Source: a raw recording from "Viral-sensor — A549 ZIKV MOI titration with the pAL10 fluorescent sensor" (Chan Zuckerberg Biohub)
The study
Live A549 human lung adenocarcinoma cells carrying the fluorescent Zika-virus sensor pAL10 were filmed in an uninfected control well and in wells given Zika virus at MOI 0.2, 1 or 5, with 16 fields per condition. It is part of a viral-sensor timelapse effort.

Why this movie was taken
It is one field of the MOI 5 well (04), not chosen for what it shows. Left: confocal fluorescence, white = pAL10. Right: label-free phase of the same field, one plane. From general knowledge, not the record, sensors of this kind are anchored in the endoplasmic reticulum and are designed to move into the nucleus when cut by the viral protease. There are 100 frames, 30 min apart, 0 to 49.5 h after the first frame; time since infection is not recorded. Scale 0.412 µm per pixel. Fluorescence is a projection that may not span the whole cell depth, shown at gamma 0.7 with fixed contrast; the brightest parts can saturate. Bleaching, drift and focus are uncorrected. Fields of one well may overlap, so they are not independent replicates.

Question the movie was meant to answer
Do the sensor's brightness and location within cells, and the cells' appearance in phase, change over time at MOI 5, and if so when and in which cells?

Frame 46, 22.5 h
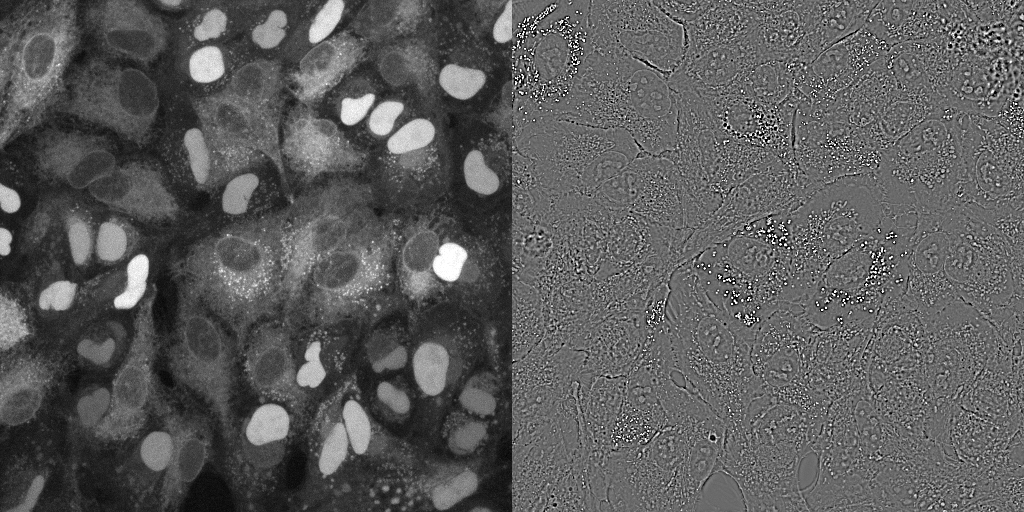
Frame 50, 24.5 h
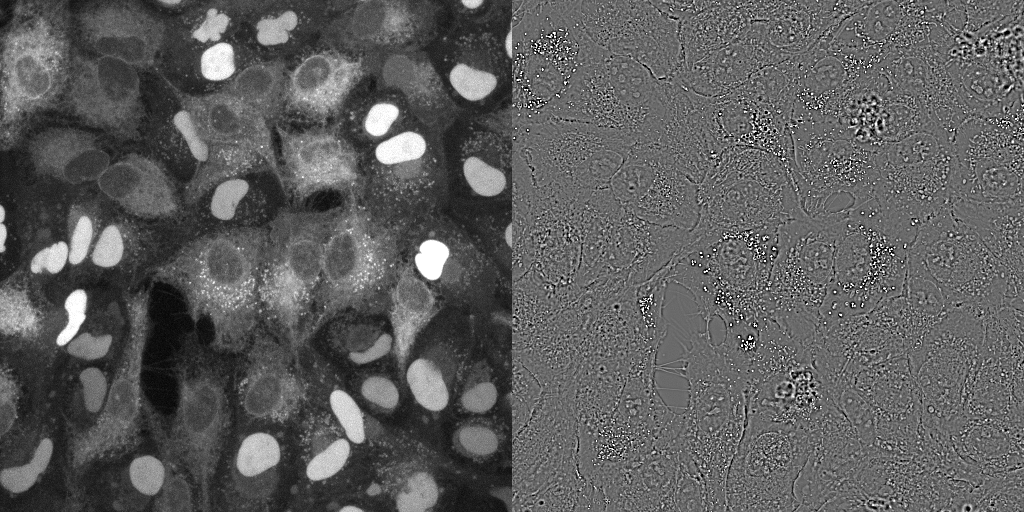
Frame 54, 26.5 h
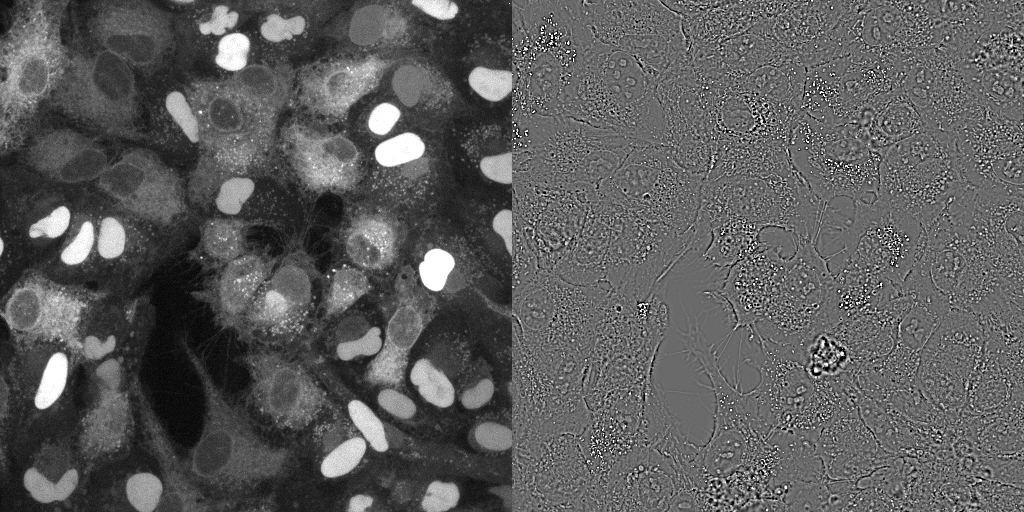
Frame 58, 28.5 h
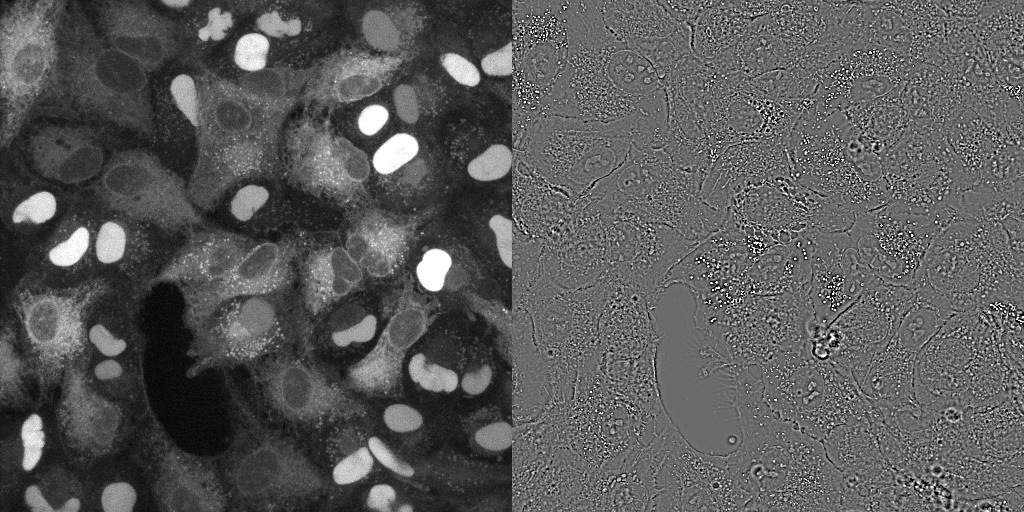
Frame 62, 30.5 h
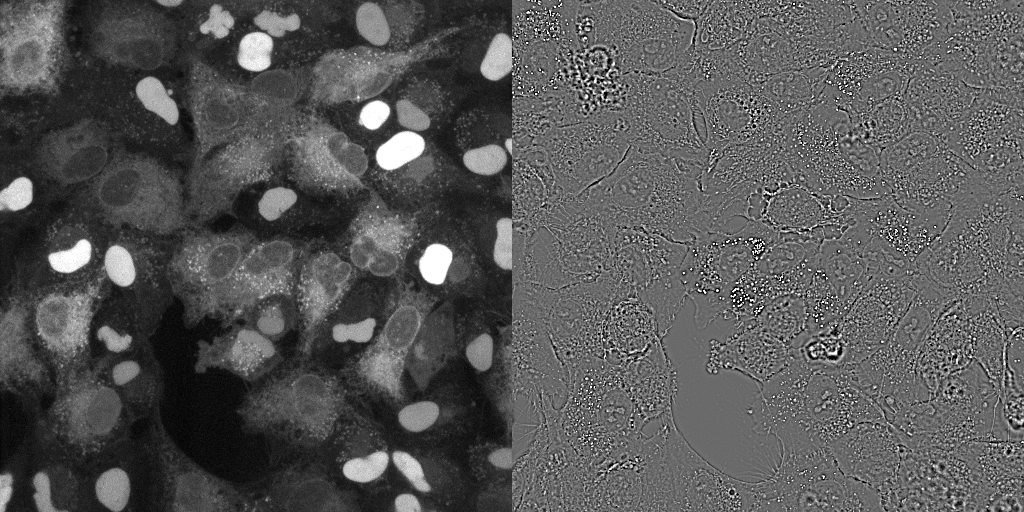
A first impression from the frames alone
Sisters born with the same freed sensor repeatedly diverge in fate. Seen: in the heart-shaped pair one nucleus becomes constricted and loses its sensor by 33.5 h, while its sister stays smooth and filled. In the weak central pair one daughter collapses within about 3 h of birth and the other still has a filled nucleus at 49 h. In the slow-mitosis pair one nucleus turns ragged by 49.5 h while the other remains compact. Sisters presumably inherit similar infection history and viral load, so the split suggests that death timing is set by unequal partition at division, chance, or local surroundings rather than by time since infection alone. This is inference from three pairs in one field.

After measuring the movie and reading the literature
Infected sister cells often die hours apart
In 4 of 10 sister pairs born from cells whose Zika sensor had already switched, one sister died within 16 hours and the other did not, which is what random pairing of the same cells would give, so no special cause of the split is shown.

Not tested, and needed for any claim about cause: fates of sisters in uninfected cells, a match for the mother's switch time, and a viral marker in each daughter. The test that could be run did not favour a special cause.

Zika-infected A549 cells in this well keep dividing after their sensor has entered the nucleus, and both daughters refill their nuclei. The first reader saw three such pairs part company. All three are real divisions, but only two show it. In the heart-shaped pair one daughter shreds and is gone by frame 68, while its sister stays filled until it leaves the field about 15.5 h later. In the weak central pair one daughter dies 2.5-3.5 h after birth; the other is filled at the end, after briefly losing and regaining its nuclear signal. In the third, a nucleus turns ragged only in the final frame, so nothing follows.

I then looked for other divisions of switched cells in five fields of the well. Ten pairs could be followed for 16 h: four split, one with both dead, five with both alive. Shuffling the same twenty daughters gives 4.4 split pairs. This agreement with chance is weak evidence. Complete sister agreement would have stood out (P = 0.003 under random pairing), but a moderate correlation would not, and even six split pairs would have P = 0.35. All four split pairs are in the main movie; none of the other four fields repeats it.

What is seen is that sisters can die far apart, 23 h in one pair with both deaths visible in phase. Shared history up to division therefore does not always fix the time of death. A broad, partly random delay is the simplest account and fits published per-cell times in the same cell type, the nearest paper I opened. Sister leukaemia cells under a drug behave oppositely. What is left as new is only the sister comparison.

One lead remains. In five of six affected pairs the first sister affected had the more indented nucleus or larger adjoining body, and Zika compartments rarely divide. One pair and two surviving indented daughters go against it, and the score was not blind.

The images are a projection that may not span the cell, so a nucleus leaving the plane could mimic loss. Phase debris or blebbing rules this out for the deaths in M1, M5, M6, M7 and E2, but the transient loss in the central survivor could be focus or projection. Saturation and gamma hide brightness differences. The record has no paper.

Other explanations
1. Unequal inheritance of the perinuclear body presumed to be the viral replication compartment (about 15%). For: in 5 of 6 pairs with a death or ragged nucleus (M1, M5, M6, M7, M8), the first affected sister had the more indented nucleus or the larger round dim body beside it; the compartment is reported to converge into one perinuclear mass and rarely divide. Against: E2 goes the other way; A1 and B1 each have an indented daughter with a large body that survives; M8 is censored; the score was post hoc and unblinded. The body was not stained, and an indented nucleus may only mean the cell is nearer death.
2. Local surroundings (about 12%). For: all 4 split pairs are in one field. Against: sisters M1, M6 and M7 were close together until one died. Not measured.
3. Mitotic damage rather than virus (about 10%). For: M7 dies 2.5-3.5 h after birth; lobed nuclei after division in M8; apparent failed cytokinesis in E1. Against: the first deaths in M1, M5, M6 and E2 come about 9-16 h after division. The control, sister fates in uninfected cells, was not run.
4. Mis-tracking, focus or projection (about 3% for M1, M6, M7, E2; higher for M5's survivor, which was followed by eye through a crowded region).

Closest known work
Nearest opened: PMC5850402, a ZIKV protease reporter in A549 cells with time from nuclear switch to death plotted per cell (over 50% dead by 16 h, about 80% by 40 h). Same virus, cells and readout idea. Left as new: only the sister-pair comparison, which the passages read do not contain; they name mitosis as future work.
PMC6303304 (opened): sister leukaemia cells under vincristine have strongly correlated times to death. Same design, a drug and not a virus, opposite outcome.
PMC10754076 (opened): ZIKV compartments converge into one perinuclear mass and rarely divide; the passages returned give no partition at mitosis.
PMC9640912 (opened): dengue protease reporter with nuclear release; no lineage data in the passages returned.
Not opened, abstracts only: PMC6848270 (non-heritable TRAIL resistance), PMC5785974 and PMC6428895 (mitochondrial content and TRAIL death), PMC12322191 (unequal organelle segregation and sister death in C. elegans), PMC5180086 (ZIKV mitotic abnormalities and apoptosis in neural progenitors).

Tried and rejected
Automatic split detection gave mostly false candidates and missed real divisions, so candidates were checked by eye and the census is probably incomplete; it needs two filled daughter nuclei, so a daughter dying at once could be missed. Dropped: B3 (the neighbouring fragmented nucleus existed before the new one formed), D1 (unclear mother, probably binucleate), A3 (signal fades with no clear death in phase), M3 (field edge), A2, M9 and B2 (less than 16 h of follow-up or left the field), M8 (changes only in the last frame). Sister brightness at single frames: first to die brighter in M1, M6 and M7, dimmer in E2, mixed in M5; left because values are gamma-corrected, some saturate and the differences are small. Field overlap by correlation gave no consistent offset. MOI 0.2 was not opened.

